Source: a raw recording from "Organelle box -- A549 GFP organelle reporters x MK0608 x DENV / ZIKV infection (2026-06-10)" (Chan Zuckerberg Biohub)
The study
Live A549 human lung adenocarcinoma cells carrying one GFP organelle marker and one mCherry virus reporter are filmed with or without dengue or Zika virus, in MK-0608 (an inhibitor of viral genome replication) or its solvent DMSO. With this marker there are four conditions: uninfected or Zika, each with DMSO or drug.

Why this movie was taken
It is one of 16 fields of well D5, Zika virus plus 30 uM MK-0608; fields of one well may overlap and are not independent replicates. Top left: GFP-TOMM20 (mitochondrial outer membrane), maximum projection that may not span the cell depth. Top right: label-free phase, one plane. Bottom left: mCherry pAL17, a ZIKV translocation sensor; from general knowledge, such sensors are anchored in the endoplasmic reticulum and move into the nucleus when cut by the viral protease. Bottom right: merge, GFP green, mCherry magenta. Four frames, 0, 6, 12 and 18 h after the first; filming began a few hours after virus was added, dose not given. 0.352 µm per pixel. Spinning-disk confocal, gamma 0.7, fixed contrast; bright parts can saturate. Bleaching, drift and focus are uncorrected, and cells can move, divide or detach unseen between frames.

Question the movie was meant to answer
In cells given Zika virus and MK-0608, do the reporter's location, the mitochondria or the cells change over 18 h, and how does this compare with the other conditions?

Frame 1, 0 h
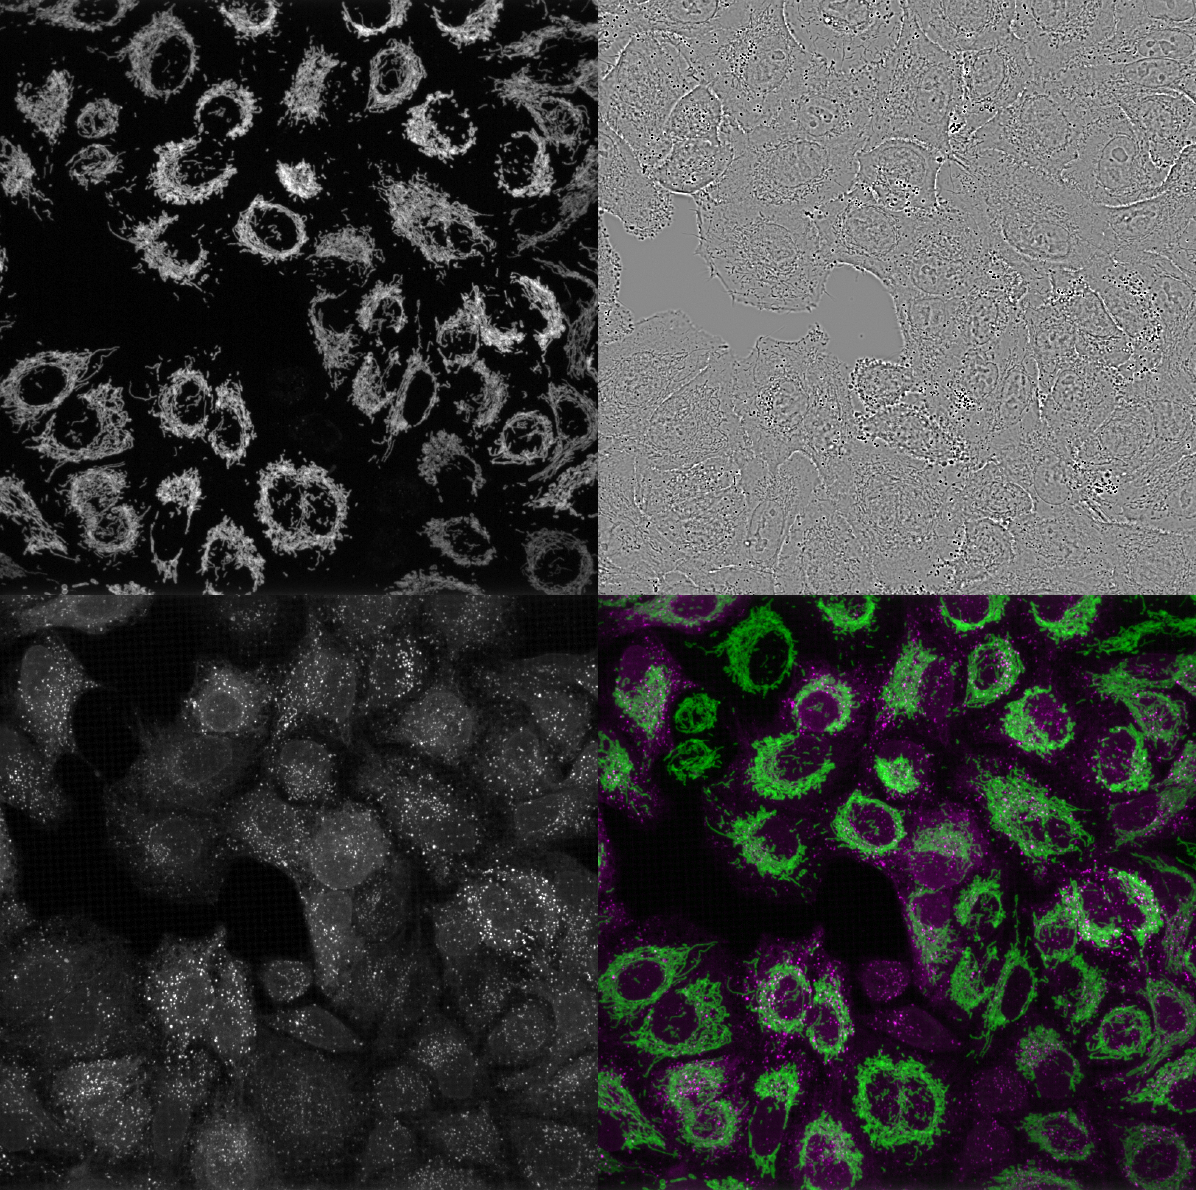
These A549 lung epithelial cells are the potential hosts. Zika virus enters by endocytosis and its RNA is translated at the endoplasmic reticulum into a polyprotein, which the viral protease NS2B-NS3 helps to cut. That protease should also release the mCherry sensor from its ER anchor, letting it enter the nucleus. MK-0608, a nucleoside analogue, blocks RNA copying rather than the protease, so incoming genomes could still make a little protease, probably too little to shift the sensor strongly. TOMM20 reports mitochondrial shape, which flavivirus infection is known to remodel toward either elongation or fragmentation.

The cells now look healthy: they are spread in a nearly confluent layer around one bare gap, with smooth, thin edges. Their mitochondria form mostly tubular networks crowded around dark nuclei, with shorter pieces toward the periphery, and a few cells barely express GFP-TOMM20. The sensor is diffuse with many bright puncta, possibly lysosomal mCherry or aggregates, and its level varies widely between cells. A few nuclei already match or exceed their surrounding cytoplasm, perhaps from cell thickness, reporter leak or early cleavage. This is therefore a starting level, not proof of infection, and judging the drug will need the untreated Zika and uninfected wells.

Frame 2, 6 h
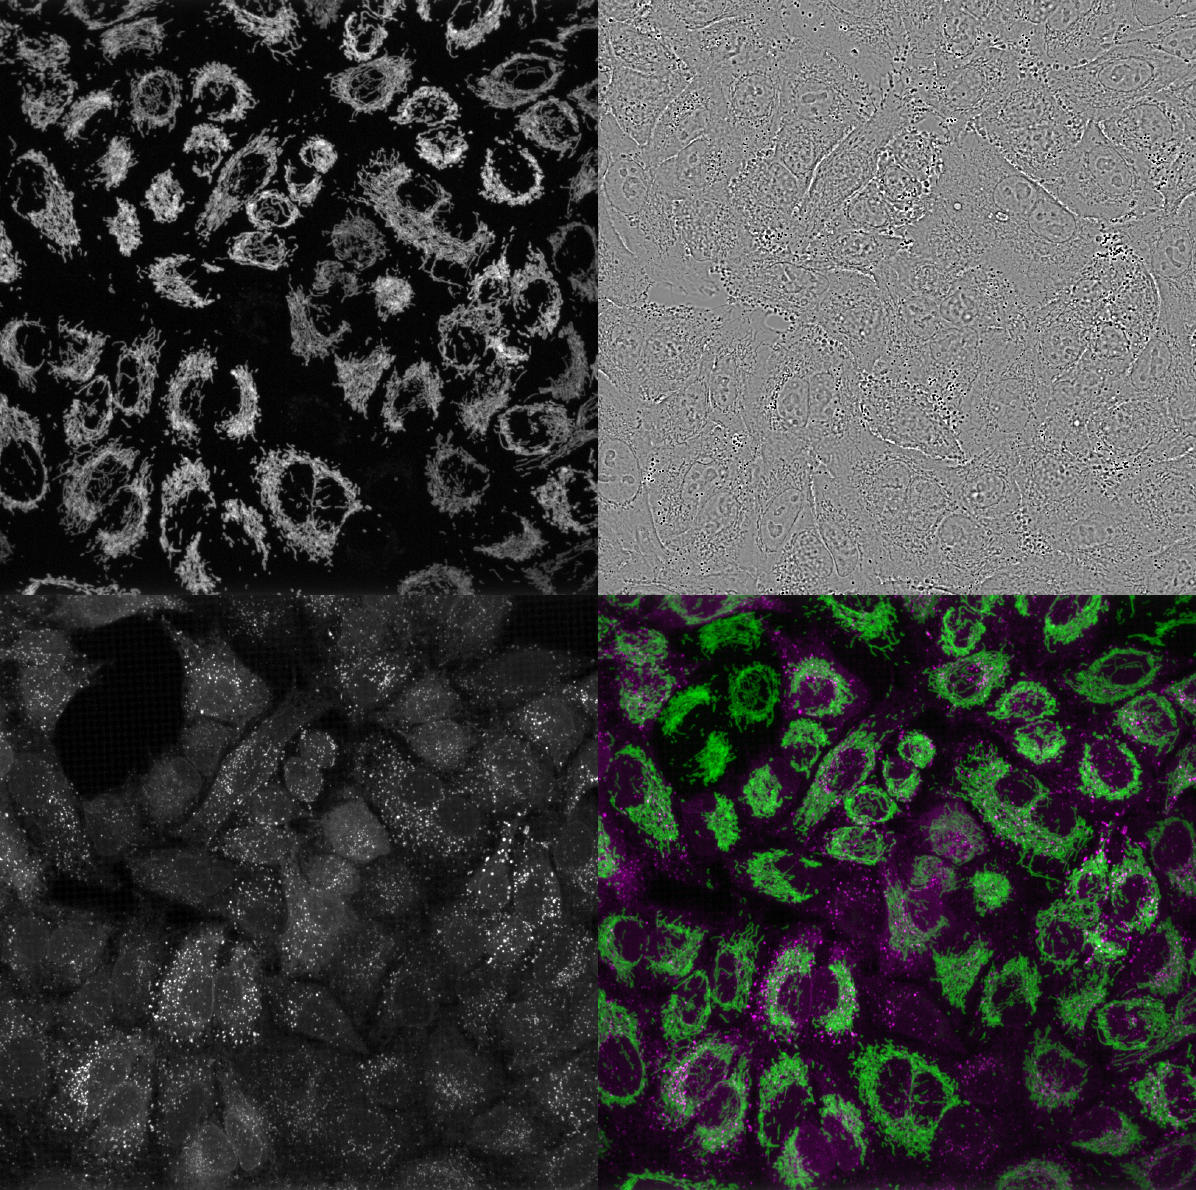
The A549 layer is behaving like healthy, motile, dividing epithelium. Cells have spread into the bare gap, shrinking it from roughly 2,000 µm² to slivers less than a tenth of that, the usual response of cells with a free edge. Division adds to this: right of centre in the upper half, a single cell has been replaced by two half-size neighbours whose TOMM20 crescents mirror each other, and a second compact pair nearby is probably also a set of daughters, though no cell is caught in mitosis itself. Neither virus nor drug has visibly stopped movement or division, and there is no widespread cell loss.

TOMM20 still marks mostly tubular networks, some now gathered to one side of the nucleus. That probably follows cell movement and crowding, as there is no layer-wide fragmentation or elongation.

The sensor remains diffuse and punctate, without a general shift into nuclei; the few nuclei with strong signal resemble those at the start. This fits too little viral protease to cut much sensor, whether through drug block, low infection or early timing. Several GFP-positive cells near the upper-left gap in sensor signal lack detectable sensor, as in the first frame, so they cannot report infection.

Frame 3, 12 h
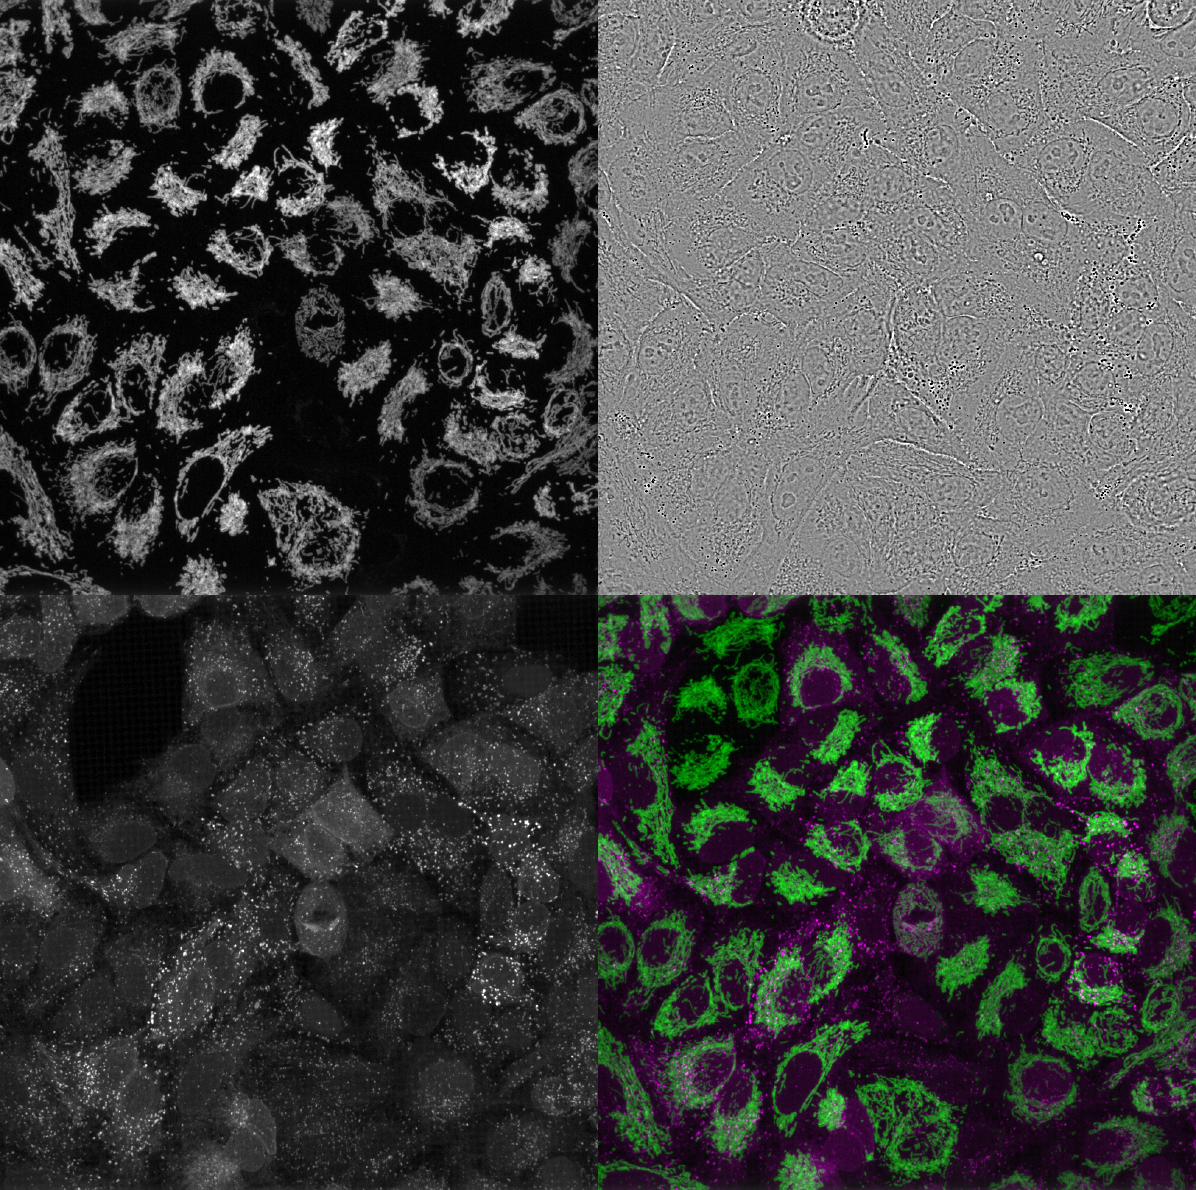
The A549 cells are still proliferating: near the centre, one has rounded into an oval, with short mitochondria dispersed around a slit that excludes TOMM20, probably the chromosome plate at metaphase. Mitochondria normally fragment and disperse in mitosis, so this shape need not be viral. The remaining bare slivers have closed, supporting migration plus division. Another cell has rounded at the upper edge, but whether it is dividing or dying is unclear.

Elsewhere TOMM20 marks tubular networks, more of them packed to one side of the nucleus, as expected with crowding.

The sensor is changing modestly: several nuclei now stand out as smooth discs matching or slightly exceeding their cytoplasm, more than at 6 h. Limited protease made from incoming genomes, or incomplete drug block, could cause this, but so could leak, nuclear re-entry of soluble sensor after division, or focus. With no strong layer-wide shift, drug-treated uninfected cells are the key comparison. The GFP-positive, sensor-negative patch persists.

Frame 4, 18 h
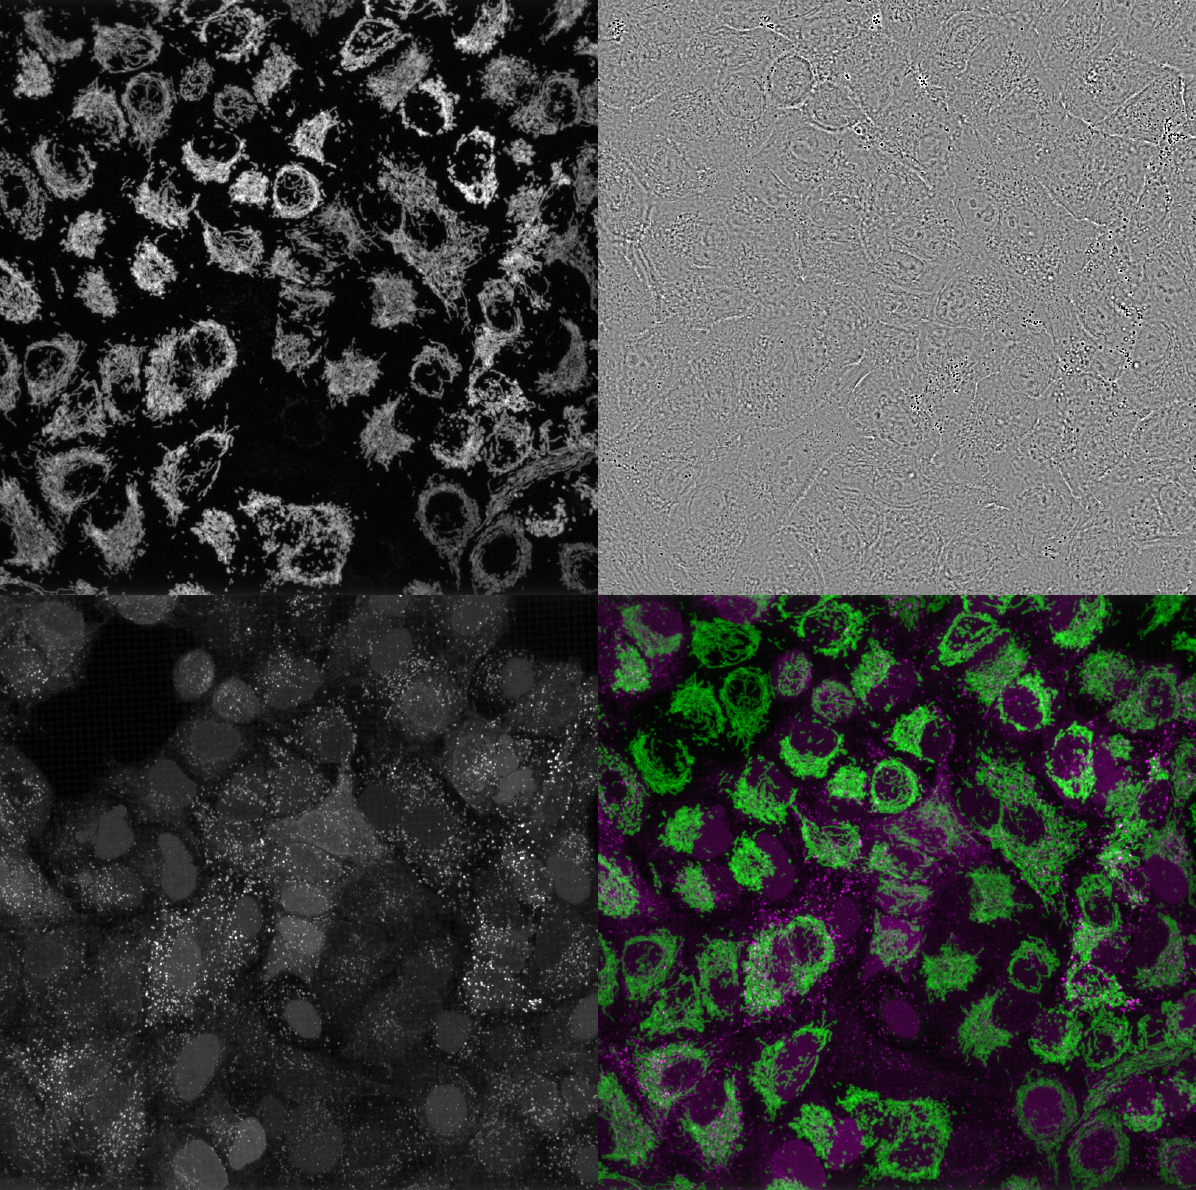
The sensor is entering more A549 nuclei: smooth nuclear discs, at least nine of them about twofold or more above their surrounding cytoplasm, are far more common than at 12 h, though many cells remain unshifted. One elongated cell in the lower left has roughly doubled its nuclear signal without a visible division, so mitotic re-entry is not the only likely route. A delayed, uneven rise fits slow cleavage by viral protease despite the drug. Leak or nonspecific cutting is a weaker explanation, because drug-treated uninfected cells filmed for the same time show no comparable rise.

The metaphase cell has probably divided, leaving two neighbours along the expected axis, both with sensor-filled nuclei. A small, rounded pair near the upper edge probably reflects another division.

TOMM20 still marks tubules in many cells, including the elongated cell and others with nuclear sensor. One large cell near the bottom now has shorter, more punctate mitochondria, and its main nucleus has filled with sensor to about 1.8 times the dim cytoplasm; a smaller cell to its right also combines punctate mitochondria with a sensor-filled nucleus. Fragmentation may therefore accompany protease activity in some cells, although local stress could also cause it. Without widespread cell loss, the layer remains viable.

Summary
Zika RNA is translated at the ER, and the viral protease should cut the sensor from its anchor so that it can enter the nucleus. MK-0608 blocks genome copying, so it should limit protease made from new genomes but not translation of incoming ones. At 0 h the A549 cells formed a nearly confluent layer around one gap, with mostly tubular TOMM20-marked networks and diffuse, punctate sensor. By 6 h they had nearly filled the gap, and by 12 h they had closed it, by spreading plus division: daughter-like pairs were present at 6 h, and a cell in probable metaphase at 12 h was apparently replaced by two neighbours at 18 h. As the layer crowded, mitochondria gathered beside nuclei in more cells, without layer-wide fragmentation. Sensor location changed later: there was no general shift at 6 h, several nuclei stood out at 12 h, and more clearly exceeded their cytoplasm at 18 h. This late, uneven rise probably reflects viral protease made despite an incomplete drug block or from incoming genomes. No widespread death was seen.

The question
The reporter changes in a subset of cells. Distinct nuclear discs at least 1.8 times their surround numbered 2, 1, 2 and 9 at 0, 6, 12 and 18 h, and 1, 3, 5 and 12 in a second field of this well. In an untreated Zika field they rose sooner (2, 6, 12, 15) and became brighter: 15 exceeded 2.5-fold at 18 h, against 3 and 8 under drug. Uninfected cells showed no sustained rise, either with drug (2, 1, 2, 0 and 1, 5, 5, 4 in two fields) or in DMSO (3, 4, 1, 2), and had at most one disc above 2.5-fold at 18 h. These are approximate counts: irregular nuclei are missed and some small whole cells are included. The drug alone therefore does not drive the sensor into nuclei. The shift follows virus addition, and MK-0608 appears to delay and weaken it, by roughly 6 h or more, without abolishing it. That is plausible at 30 µM, because related flaviviruses, and Zika at comparable levels, are half-inhibited at about 5 to 15 µM of this compound in other cells (PMC4862633).

Mitochondria stay largely tubular: small round pieces made up 11% of TOMM20 area at 0 h and 12% at 18 h, close to uninfected fields (9 to 11% at 0 h, 10 to 12% at 18 h), whereas untreated Zika rose from 11 to 15%. Untreated Zika cells also included shrunken, broken nuclei and cells with diffuse TOMM20, while the drug-treated cells here kept spreading and dividing. Each condition is one well sampled by one or two fields, and no viral protein or RNA was measured, so the size of the drug effect needs replicate wells.

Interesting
1. Nuclear sensor and mitochondrial fragmentation coincide in some cells but not all. At 18 h one large cell and a smaller one have punctate mitochondria and sensor-filled nuclei, yet other cells with still stronger nuclear signal keep tubules. Fragmentation may follow protease activity after a lag or above a threshold, as the more fragmented untreated Zika field suggests; Zika fragments mitochondria in neural cells (PMC7785723). Confidence is moderate. Score both per tracked cell, then stain for NS3 and double-stranded RNA.

2. The large cell appears binucleate from the first frame, with mitochondria running between two adjacent nuclei at 0 and 6 h, and its network becomes punctate by 18 h as its main nucleus gains sensor. It may have failed cytokinesis before filming, and infection or stress could explain the later change. Confidence is moderate for two nuclei, low for cause. Use DNA and membrane stains, membrane-potential dye and frequent imaging.

3. A patch of GFP-positive cells lacks detectable sensor in all four frames, suggesting a related group that lost or silenced the reporter. Confidence is high for low signal, low for cause. They would be missed in infection counts; test mCherry DNA and RNA in sorted cells, and stain them for viral protein.

